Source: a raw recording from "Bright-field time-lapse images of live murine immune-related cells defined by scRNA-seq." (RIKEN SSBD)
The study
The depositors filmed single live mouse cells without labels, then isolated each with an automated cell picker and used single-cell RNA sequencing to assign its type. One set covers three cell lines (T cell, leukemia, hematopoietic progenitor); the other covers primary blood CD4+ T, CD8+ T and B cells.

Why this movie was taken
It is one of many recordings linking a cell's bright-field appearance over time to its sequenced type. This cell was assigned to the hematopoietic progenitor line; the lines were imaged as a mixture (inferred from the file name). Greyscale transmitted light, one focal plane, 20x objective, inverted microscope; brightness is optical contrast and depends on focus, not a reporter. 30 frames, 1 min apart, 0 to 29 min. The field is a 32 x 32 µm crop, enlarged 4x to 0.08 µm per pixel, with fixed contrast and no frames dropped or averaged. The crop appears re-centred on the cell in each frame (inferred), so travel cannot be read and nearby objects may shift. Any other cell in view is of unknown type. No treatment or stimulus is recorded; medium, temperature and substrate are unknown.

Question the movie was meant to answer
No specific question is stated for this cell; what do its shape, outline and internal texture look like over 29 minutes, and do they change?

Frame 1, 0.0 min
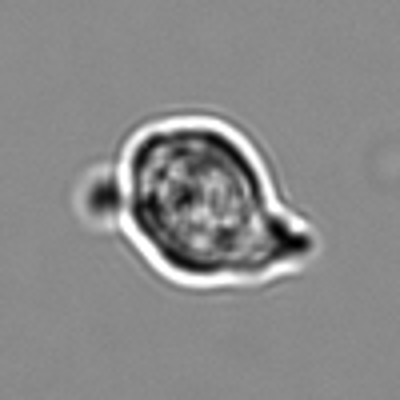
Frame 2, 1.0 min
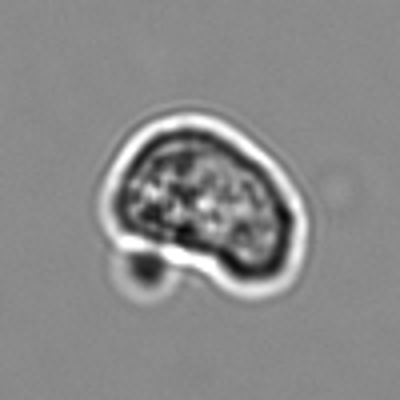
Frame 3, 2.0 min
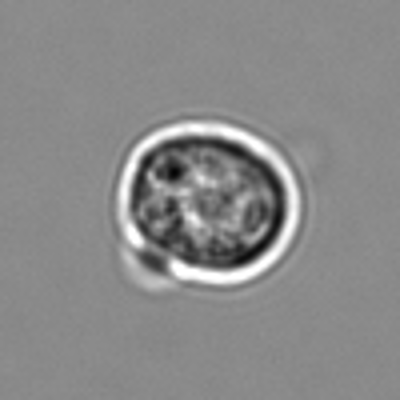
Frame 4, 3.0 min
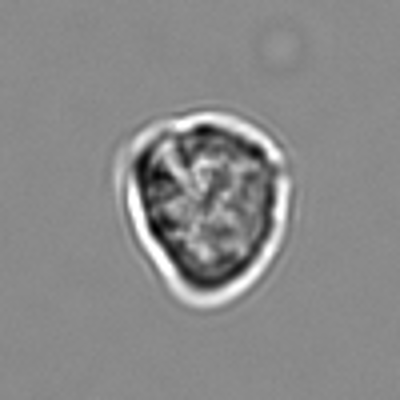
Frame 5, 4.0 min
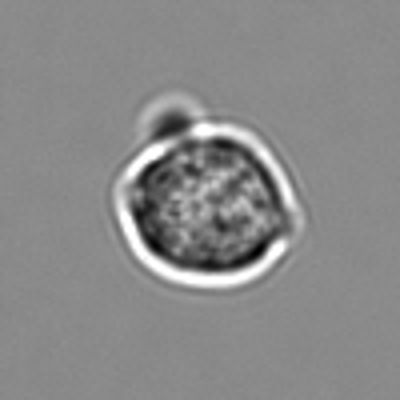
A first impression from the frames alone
Knob wanders at first, then becomes parked opposite the protrusive pole, as a particle carried rearward by cortical flow would. Frames: the knob is opposite the projection at 0 min, less than a right angle from the lobe at 1 min, flattened at the edge at 2 min, and nearly lost except for a doubled rim at 3 min. From 4 min it stays broadly opposite the protrusive pole. Established: polarised leukocytes can carry bound surface particles or crosslinked receptors toward the rear. Inference: lasting opposition therefore does not by itself show that the knob is a uropod. A bound particle or vesicle swept to the rear would also collect there, and its early path would report the onset of cortical flow. Alternatively, a real process was briefly tilted out of view.

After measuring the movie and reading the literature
A knob stays opposite a cell's changing tip
In one blood-progenitor cell, a small blurred knob shifts early and then stays roughly opposite the cell's changing tip, but the film does not show whether it is stuck debris or the cell's own tail, nor what moved it.

The transport explanation was not supported by the one test of it that could be run, and its other tests cannot be run on this film. What stands is a positional observation in 1 cell of 1 movie.

A dark, blurred knob lies opposite a projection at 0 min (161 degrees), at a right angle to the lobe at 1 min (87), flat against the edge at 2 min and unmeasurable at 3 min. By 4 min it has shifted about 114 degrees round the margin; later steps average 15 degrees. From then on it is at least 120 degrees from the tip in 23 of 26 frames automatically, or 26 of 26 after three unblinded corrections. Without corrections, the 13 frames with a clear projection are all at least 129 degrees apart.

This is not made by the measurement alone. Sham knobs on three other progenitor cells gave averages of 88-107 degrees, even with the same mask cut. But the frames are correlated: thinned automatic data give p from 0.006 to 0.29, and one of 25 time-shifted pairings matches the corrected average. The knob itself drifts over about 130 degrees of the crop.

If flow kept sweeping the knob rearward, a displaced knob should move back toward the point opposite the tip. It did not detectably do so (r = 0.10 corrected, -0.03 automatic). Simulated pulls of 20% of the offset per minute would usually have been detected, 10% usually not. The pole does not demonstrably avoid the knob either (24-28% of controls match). The early passage could be transport, rolling of the cell or a tilted process; it happened once, through an unreadable frame.

The knob's identity is also open. Its disk-and-halo look resembles fainter spots in 2 of 5 other movies, and a bright rim often separates it from the cell. Yet the rim sometimes disappears, and another progenitor has a broad lobe that changes direction and merges with the body, as a cell's own process might. None of 5 other movies repeats the held knob. The crop hides travel, so 'rear' is inferred. Enlargement and fixed contrast cannot create the knob, but one focal plane and one frame per minute can hide its path.

The record reports nothing on this and no associated paper was found. The nearest paper opened shows Neisseria transported on neutrophil membranes to the uropod, and cites beads doing the same; in detached Dictyostelium, beads do not follow the flow. What is left as new is one ambiguous example. The first reader was right that opposition does not prove a uropod; it does not prove a carried particle either. Membrane dye, cytosolic bleaching and rapid imaging of added beads, with the substrate in view, would decide.

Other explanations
1. The cell's own rear process or uropod, tilted out of view at 2-3 min: about 40%. For: neck-like frames, persistent opposition, the moving lobe in 1 of 5 other movies. Against: compact defocused disk and intervening rim in many frames. Not excluded.

2. Rolling of the whole cell carrying a fixed knob: not excluded for 1-4 min. Texture tracking cannot decide; consecutive peak correlation 0.31 against 0.28 for distant frames, though a synthetic 40 degree turn was recovered.

3. Stable knob, with the protrusive pole re-forming away from it: possible, but not shown. The pole-step test gave r = 0.43 corrected and 0.32 automatic, yet 24% and 28% of rolled controls did as well. It is not distinguishable from chance.

4. Geometry and slow common directions: explain the expected 110 and part of the rest; one rolled pairing in 25 matches the result.

5. Reversed polarity: the spiky taper could be a trailing retraction tail and the knob lie at the front. Out-of-focus arcs beside the taper late in the movie fit a ruffling front better, but travel is unreadable.

6. Merely overlapping neighbour debris: unlikely, since the knob stays about 7-9 um from the body centre in the frames placed.

Rivals 2-5 concern motion or geometry and overlap with either identity.

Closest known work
Nearest: PMC3174955 (opened, passages read). Piliated Neisseria meeting a neutrophil pseudopod are transported on the plasma membrane to the uropod; it cites earlier work in which protein-coated latex beads do so too. Same: a surface-bound body at the rear. Differs: human neutrophils, identified cargo, known direction, frames every 5 s. What is left as new here: only one unlabelled possible example in a mouse progenitor line, with no mechanism shown.

PMC12849310 (opened, passages): detached Dictyostelium have rearward actomyosin flow while attached beads show no net displacement. A counterexample to inferring bead transport from cortical flow.

PMC2794375 (opened, passages): flotillins accumulate in uropods of migrating haematopoietic cells, including work on progenitors. Same: polarised progenitors. Differs: molecular label, no carried body.

PMC9614430 (opened, passages): review of surface flows in amoeboid cells; background only.

PMC5299216 (not opened, abstract): beads on fibroblast lamellipodia move rearward by actin polymerisation; adherent cells.

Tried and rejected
My earlier statement that the pole is weakly biased to move away from the knob is withdrawn: 24-28% of rolled controls match it. My earlier '0 of 5' omitted the moving lobe in plate12_75; now reported.

Automatic rim segmentation failed in 26/30 frames. A residue detector missed many knobs. Texture rotation failed on real frames. Gain 2 saturated the main movie. Debris was not used to infer travel.

Could processing produce it? No projection or averaging was applied and no frames were dropped. Fourfold bicubic enlargement and fixed contrast cannot create a knob about 60-110 grey levels below background, s.d. 1.1-1.4, in most frames. Re-centring shifts but should not rotate the view, so relative angles survive while travel is lost. One focal plane can make the knob vanish or seem detached, and one frame per minute can hide its path; 29 min is too short to tell lasting opposition from two slow directions with confidence.

